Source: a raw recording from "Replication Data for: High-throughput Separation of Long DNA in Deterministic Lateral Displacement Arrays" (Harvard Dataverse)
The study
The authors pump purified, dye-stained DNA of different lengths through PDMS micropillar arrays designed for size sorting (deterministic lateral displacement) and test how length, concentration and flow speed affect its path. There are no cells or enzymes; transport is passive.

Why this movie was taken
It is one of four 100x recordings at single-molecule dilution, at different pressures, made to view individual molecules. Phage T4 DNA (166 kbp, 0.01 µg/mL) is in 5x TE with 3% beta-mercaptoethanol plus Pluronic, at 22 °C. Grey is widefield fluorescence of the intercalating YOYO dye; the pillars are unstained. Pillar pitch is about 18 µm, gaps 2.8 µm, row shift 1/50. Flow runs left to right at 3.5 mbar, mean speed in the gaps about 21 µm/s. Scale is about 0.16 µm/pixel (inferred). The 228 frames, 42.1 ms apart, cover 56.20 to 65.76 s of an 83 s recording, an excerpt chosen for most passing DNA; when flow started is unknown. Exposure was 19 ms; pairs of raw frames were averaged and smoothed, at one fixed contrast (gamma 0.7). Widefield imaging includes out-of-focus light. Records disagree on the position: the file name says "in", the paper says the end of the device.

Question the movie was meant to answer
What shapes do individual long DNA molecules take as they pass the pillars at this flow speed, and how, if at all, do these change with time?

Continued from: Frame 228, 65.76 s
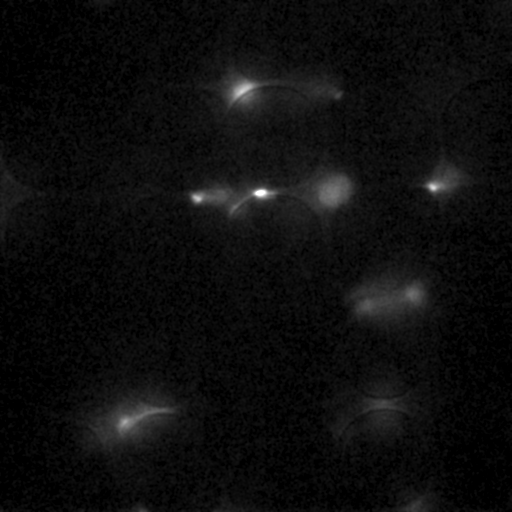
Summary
T4 DNA is a flexible coil carried passively through alternating fluid environments. Flow converges on each gap, so a molecule's front outruns its rear and the chain opens; beyond the gap, flow spreads and slows, the front brakes and the rear catches up. Compact molecules moved at about 30 µm/s in the gaps and 13 µm/s in the wide spaces. Molecules repeated this cycle throughout, roughly once per 18 µm period. At 58.43 s a second-lane chain, linked by a faint bridge about 14 µm long, folded to 4 µm as its rear advanced 12 µm and its front 3. Its ends closed no faster than the flow's own slowing would bring them together, so compression by flow can account for the collapse, though some elastic recoil is not excluded. From 62.60 to 63.36 s a third-lane chain shortened from 10 to 6 µm in 0.25 s, then reopened to 10 µm. Some molecules lay crosswise in the wide space (60.96 s). Two third-lane molecules repeatedly closed up and parted (59.53–61.72 s). Slower, hazy coils were overtaken, probably at other depths. Second-lane molecules were still changing by position at 65.76 s.

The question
The movie answers this partly. At this speed the molecules appear as compact clumps of about 4–5 µm, tilted or crosswise rods, hooks, zigzags, arches and front-heavy strands commonly 8–14 µm long, well below the roughly 56 µm contour. Shapes change within tenths of a second, mainly with position: extension toward gaps, packing beyond them (58.43, 60.96, 63.36, 65.76 s). Averaged over the sharper pieces of DNA in the upper three lanes the effect is modest, with a typical length of about 5 µm at gap entrances and 4 µm in the wide space, because individuals differ: some cross gaps compact (59.02, 61.72 s). I saw no steady drift over 9.6 s. The movie cannot settle full three-dimensional shape, whether some overlapping strands are one chain or two, or dependence on pressure. Wall glow and defocus also blur some outlines.

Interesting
First, molecules reaching similar gap entrances open differently: at 61.34 s two chains lengthened by about 4–5 µm while a third stayed near 4–5 µm long. Starting fold may decide this, as in "molecular individualism". The difference is clear, the cause uncertain; tracking many molecules with depth-resolved imaging could separate folding from depth and flow path.

Second, two third-lane molecules cycled between roughly 4 and 9 µm apart (59.53–61.72 s), and other strands overtook hazy coils or each other without visible linkage (59.53–60.96, 63.91–64.54 s). Close approach therefore need not mean attraction or entanglement. I am fairly confident; two-colour DNA, compared with tracer beads, would test it.

Third, packing often began at the leading end while the tail stayed straight (61.72, 63.91 s). Repeated folding could change a molecule's effective size, and so its DLD path, but that consequence is speculative. Varying pressure and buffer viscosity, with simulated chains in the measured flow, could separate compression from recoil; tracking over many rows could relate folding to sideways displacement.

